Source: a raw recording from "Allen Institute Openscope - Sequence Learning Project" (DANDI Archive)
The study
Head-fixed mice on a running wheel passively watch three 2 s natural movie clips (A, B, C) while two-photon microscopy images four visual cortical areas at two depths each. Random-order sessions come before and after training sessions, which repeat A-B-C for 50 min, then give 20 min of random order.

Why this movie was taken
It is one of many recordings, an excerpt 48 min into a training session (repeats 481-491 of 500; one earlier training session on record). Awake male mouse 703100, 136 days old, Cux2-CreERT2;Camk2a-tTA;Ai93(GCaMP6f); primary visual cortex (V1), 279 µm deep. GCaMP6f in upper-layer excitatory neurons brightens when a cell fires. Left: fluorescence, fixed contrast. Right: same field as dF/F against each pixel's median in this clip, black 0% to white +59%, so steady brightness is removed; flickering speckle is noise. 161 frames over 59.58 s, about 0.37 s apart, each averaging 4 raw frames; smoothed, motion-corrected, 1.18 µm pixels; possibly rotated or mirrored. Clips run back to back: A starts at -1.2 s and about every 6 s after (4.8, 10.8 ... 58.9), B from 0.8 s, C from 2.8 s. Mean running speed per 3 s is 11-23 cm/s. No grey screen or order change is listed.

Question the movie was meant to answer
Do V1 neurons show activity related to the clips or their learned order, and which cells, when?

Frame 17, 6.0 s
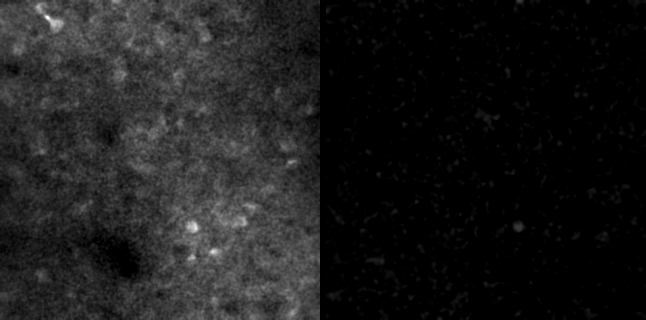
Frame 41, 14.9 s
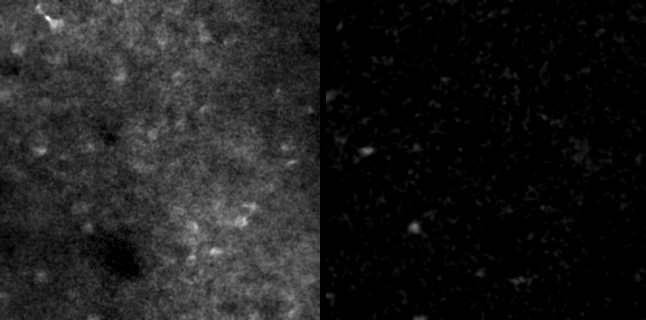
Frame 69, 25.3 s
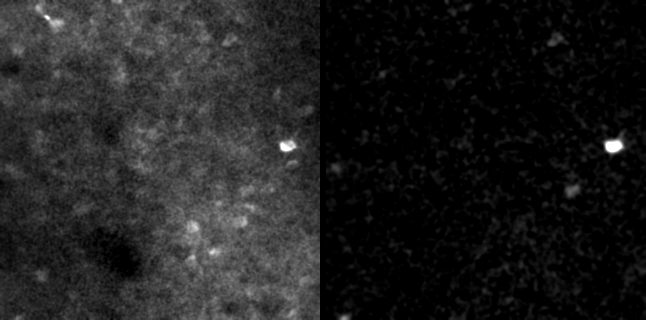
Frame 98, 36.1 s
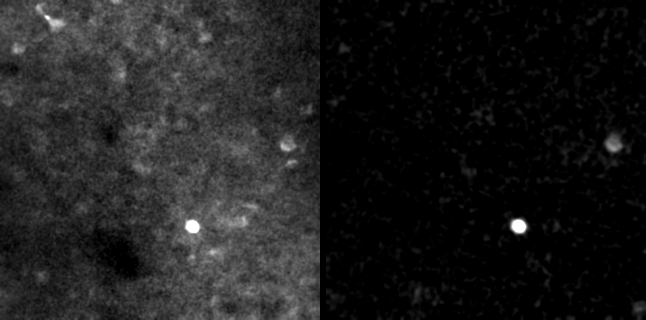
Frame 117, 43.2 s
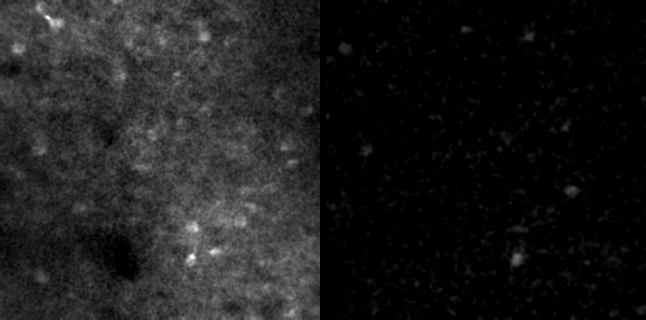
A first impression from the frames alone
One population burst, at a clip boundary that passes quietly on the other repeats. Seen: about 18 cell bodies are bright at 26.8 s by my earlier count, against one to four usually, and several are still bright at 27.2 s. No other B-to-C switch does this. GCaMP6f reports late, so spikes at 26.8 s probably began in late B, not in response to C. A right-margin neuron had already exceeded the dF/F ceiling at 25.3 s and the round neuron fired at 26.4 s, so the burst sits inside a longer active period. Inference: a recurrent-excitation or arousal event, perhaps tipped by a late-B prediction or transition signal. A rare epileptiform event, known in this mouse line, is not excluded.

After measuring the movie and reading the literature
One large near-synchronous burst at a clip switch
In one mouse watching three looping movie clips, 16 of 106 active spots (10 of 96 on a strict count) in a patch of visual cortex began to light up within about 0.4 s at one clip switch, the largest such event in that minute, but its cause is untested and its link to the clips rests mainly on two cells.

What cannot be tested comes first: no eye, pupil, face or fine running trace, no other plane and no other repeat was available, so the cause of this event is not shown.

Seen: at 26.8 s, 16 of 106 ROIs begin to brighten in one 0.37 s frame, where no frame outside the burst exceeds six. Shuffles, including those that keep clip timing, never reached 16. On a strict set without possible dendrites and neighbours it is 10 of 96, still above chance (p=0.002; clip-preserving 0.009). Two harsher measures are not: the strict number active (p=0.055 and 0.28), and ROIs chosen without the burst frames (8 of 94, p=0.09 and 0.39). The event is therefore the largest start in this minute, or tied, and much of its excess comes from cells seen firing only then.

Processing: this is one plane, so no projection. Averaging four raw frames can merge events up to 0.37 s apart and hides their order and any leader; it cannot make silent cells light. Motion correction left at most 0.2 px, the dark vessel stayed flat and almost no cell dimmed. A one-minute excerpt cannot say how rare such events are.

The switch is not quiet on other repeats: participant onsets are 0,0,1,3,[21],5,2,4,0,1. But the clip link is narrow. Six of 22 participants ever start in that frame on another repeat, and without two cells the strict count is 1 of 19, at chance. A shared active state fits somewhat better: the burst repeat has the highest clip-corrected brightness and the joint-fastest running bin, and elsewhere participants rise and fall with other cells (rho 0.76, p=0.018), although three companion tests are not significant. I therefore favour a state-dependent surge joining a few clip-driven cells, at about 45%, over a surge without clip link, at 30%.

Timing leans to late B but is unresolved, and nothing separates prediction from B's last images. Three days later the same cells do not burst together. Epileptiform activity is known in one of seven mice of this genotype but is described as recurrent and typically absent from visual cortex.

The nearest work opened, PMC8376248, already establishes L2/3 ensembles, some appearing in one session only. Left as new is a single event at a trained clip switch, with an echo carried mainly by two cells on the next three loops: a lead from one mouse and one minute, not a finding.

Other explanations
1. Recurrent or arousal event with no clip link, falling at the switch by coincidence: about 30%. For: the clip link rests on two cells; 15 of 21 are silent at other switches; fastest running bin. Against: those two cells recur at the switch on the next three repeats.
2. Chance overlap of sparse cells: about 8%. For: burst-blind ROIs p=0.09 and 0.39; strict active count p=0.055 and 0.28. Against: all-ROI starts never reached in 4000 shuffles, strict starts p=0.002 and 0.009.
3. Learned transition or prediction signal: about 6%. For: activity gathers near transitions after training (PMC10849505); timing leans to late B. Against: few onsets on most repeats; 0-1 participants active at each switch three days later. No order change or omission to test it.
4. Epileptiform event: about 4%. For: 1 of 7 Cux2;Camk2a;Ai93 mice. Against: described as recurring at about 0.1-0.5 Hz and typically absent from visual cortex; one event here. No LFP or widefield record.
5. Lasting tag left by the burst: about 4% (novel case).
6. Z-motion, flash or splice: about 3%. Against: checks. Z-motion was tested only indirectly.

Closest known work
Nearest: PMC8376248 (passages opened): coactive ensembles in awake mouse V1 L2/3, spontaneous and evoked, tested with circular-shift surrogates; some appear in one session only. Same: L2/3 coactivity against shifted surrogates. Differs: recurring patterns, where this is one event. Left as new: only its place at a trained clip switch and the weak echo on the next three repeats.
PMC8397750 (passages opened): V1 cells respond to a repeated movie in brief, time-locked episodes of variable gain. Same: time-locked sparse firing. Differs: gain across weeks, not between repeats.
PMC10849505 (passages opened): after ABCD training, more V1 L2/3 cells peak near transitions. Same: training, transition timing. Differs: gratings, averages, omission tests.
PMC5604087 (passages opened): epileptiform events, including 1 of 7 mice of this genotype. Differs in rate, form and usual area.
PMC11015011 (passages opened): stimulus-evoked L2/3 ensembles and running. Differs: reliable ensembles to oriented stimuli.

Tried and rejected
Motion, brightness and splice artefacts. Display blob count of 52 in frame 73, inflated by field glow. Broad clip-locking of the burst cells: fails without two cells. Same cells bursting together three days later. Dating spikes within the frame. My first draft called running unremarkable from misread bins; it is the joint-fastest bin. First registration attempt failed on a code error, redone in a check. Checks found nothing closer; a check was refused at the search limit. Not possible here: unaveraged frames, pupil or face, other planes, the remaining repeats.

